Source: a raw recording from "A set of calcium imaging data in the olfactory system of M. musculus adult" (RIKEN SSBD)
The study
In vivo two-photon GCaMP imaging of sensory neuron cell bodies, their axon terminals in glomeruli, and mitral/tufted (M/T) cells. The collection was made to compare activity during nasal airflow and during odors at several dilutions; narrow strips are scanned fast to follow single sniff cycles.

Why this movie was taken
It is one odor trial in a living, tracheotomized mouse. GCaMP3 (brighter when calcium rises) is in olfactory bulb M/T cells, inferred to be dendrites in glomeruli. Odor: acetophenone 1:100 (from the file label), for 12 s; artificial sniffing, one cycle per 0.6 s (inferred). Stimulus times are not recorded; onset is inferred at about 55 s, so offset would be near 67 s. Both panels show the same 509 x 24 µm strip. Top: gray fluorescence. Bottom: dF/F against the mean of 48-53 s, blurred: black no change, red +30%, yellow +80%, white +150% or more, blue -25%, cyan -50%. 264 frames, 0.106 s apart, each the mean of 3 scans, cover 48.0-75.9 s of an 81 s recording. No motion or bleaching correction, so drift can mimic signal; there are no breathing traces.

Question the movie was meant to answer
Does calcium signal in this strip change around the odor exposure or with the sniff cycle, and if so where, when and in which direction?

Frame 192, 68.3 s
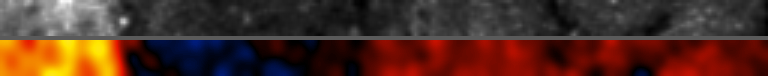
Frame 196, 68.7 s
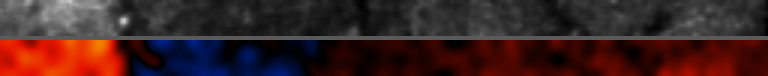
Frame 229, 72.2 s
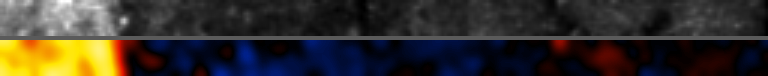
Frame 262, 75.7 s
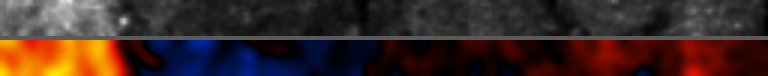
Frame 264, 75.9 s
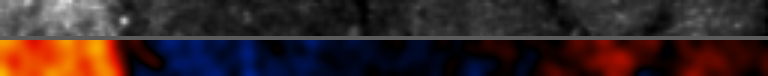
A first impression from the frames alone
One glomerular territory misses a sniff beat at odor end, then resumes strong sniff-paced excitation for at least 7 s while its neighbours go quiet. The leading tufts dim steadily from about 60% to 25% above baseline (68.3-68.9 s), skipping the beat expected near 68.4-68.5 s. They jump to 68% at 69.1 s and then pulse every 0.6 s between about 50 and 85%, fading to 30-55% by 75.9 s. My notes record the same pause and return in three repeat trials. Mid-strip tufts lose the same beat but never regain large pulses. Airflow before the odor moved the leading tufts by only about 3%, so airflow alone does not explain the return. Candidates are residual odor on high-affinity receptors, sensory neurons recovering from block at high concentration, reverberant tufted-cell excitation gated by each sniff, or a valve switch that briefly interrupts flow and leaves diluted odor behind. The pause is the odd part, because simple washout should taper without missing a beat.

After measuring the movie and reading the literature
One glomerulus skips a sniff, then keeps responding
In four of four trials in one mouse, when a 12-second odor ends, one patch of olfactory bulb nearly skips one sniff and then pulses with every sniff for at least six more seconds; leftover odor is the simplest reason, but no odor or airflow record exists to test it.

What cannot be tested comes first: there is no odor or airflow trace, no blank, no other dilution and no second animal, so the cause is open.

What is seen, in 4 of 4 trials: one glomerular territory at the left end follows 20 artificial sniffs of acetophenone, nearly skips the next, then pulses with each sniff until the movie ends. In main it falls from 0.95 to 0.25 between 67.9 and 68.9 s and returns to 0.67 at 69.1 s. The gap is 1.26-1.29 s against a 0.6 s cycle, and it shifts with odor onset, about a second later in main. The rise in cycle 21 is zero and in cycle 22 0.38-0.43. 'Misses' is a little strong: a kernel fit leaves a small resolvable input in cycle 21 in 2 of 4 trials. Pulses after the gap are near odor size and end at this territory's border.

Could processing have made it? Frames average 3 scans over 0.106 s, far shorter than a cycle; one fixed baseline and a 4 µm blur cannot remove one beat; the gray panel shows it in all four. Trial averages were used only for the maps; each trial shows the gap alone.

The mid-strip territory also loses cycle 21, then returns to its airflow-sized beat. Its phase moves 7-27 ms earlier, whereas the leading pulses come 62-68 ms later than in odor, about 50 ms by peak time. Weaker odor is one inferred reason. Pre-odor airflow pulses in this territory are also late, so the timing is not specific.

The ordinary reading is lingering odor. The nearest opened paper, PMC6597857, saw small transients after odor and named incomplete clearance. Long post-odor glomerular activity is known too (PMC13066794). Left as new is the order: one nearly empty sniff, then near-full pulses.

Against my reading: washout alone should not skip a beat, the delay hardly grows as pulses shrink, and the mid-strip shows no clear odor-sized return. The extra step could be a purge, a one-cycle flow drop, or brief adaptation. Evidence on stopped flow is mixed: the clock is unshifted and 2 of 4 trials have a leading residue, but mid-strip residue is below later airflow beats in 2 of 4, and the last leading airflow beat before odor is weak in 3 of 4.

A photoionization and flow trace at offset, lower dilutions, blanks, and sensory-axon imaging of this glomerulus would decide.

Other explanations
(1) Neural or receptor afterresponse without matching external odor (recovery from adaptation, or sniff-gated after-excitation, with about one cycle of post-offset suppression). For: pause then near-full return, 4 of 4; nearly flat delay. Against: needs a 7 s internal drive; no direct evidence. About 25% for the after-pulses.
(2) Nasal flow stopped for one cycle, odor remaining (pause only). For: leading and mid-strip territories both lose cycle 21 in 4 of 4. Against: cycle 22 returns on an unshifted clock; leading cycle 21 holds a resolvable residue in 2 of 4; mid-strip residue is above its no-pulse range in main and other2, but other2 and other4 are below their later airflow beats, which goes the other way. Before odor the last mid-strip beat is present in 3 of 4, but the leading beat is absent or small in 3 of 4 and averages 0.006 versus about 0.035, which would fit a flow disturbance at switching. Not excluded; about 20% for the pause, overlapping the other accounts.
(3) Enhanced clean-air airflow response. For: locked to sniffs; pre-odor airflow pulses in this territory also peak late (0.09-0.11 s), so after-pulses lie between airflow and odor timing. Against: 6 to 10 times larger than before odor, while mid-strip airflow pulses did not grow. About 12%.
(4) Motion, clipping, splice, display or averaging. Under 2%.
(5) Slow indicator decay only: contradicted by new rises of 0.38-0.43 in cycle 22 in 4 of 4. Under 1%.

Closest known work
Nearest: PMC6597857 (passages opened). Artificial inhalation and two-photon imaging of mitral/tufted cells; small transients right after odor attributed to incomplete clearance. Left as new: pulses of near-odor size for at least 6 s, one nearly empty cycle first, later phase.
PMC13066794 (passages opened): mouse glomerular OFF activity and odor information outlasting odor, acetophenone among odors, PID-checked. Differs: OFF anticorrelated with ON; here the same ON glomerulus resumes.
PMC8059884 (passages opened): glutamate onto M/T dendrites may return slowly after offset. No gap in the passages.
PMC3578271 (passages opened): OFF responses in 2% of responding glomerular regions; transient.
PMC3610170 (passages opened): apparent offset responses from sniff bursts; here the cycle is fixed.
PMC6397952 (passages opened): valves balanced to limit switching pressure transients. PMC4585128 (opened, no match).

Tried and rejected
Rejected: motion, clipping (at most 1.8%; my earlier 'under 1%' covered only part of the main movie), indicator decay, a shifted sniff clock (mid-strip phase moves up to 27 ms, in the opposite direction).
Inconclusive: stopped flow in cycle 21, tested with residual-resampled null and airflow-sized pulses, mixed across trials; flow disturbance at odor onset, mid-strip beat present in 3 of 4 but leading beat weak. Growth of delay with washout: small at most (-4 to +18 ms). Source paper not found.

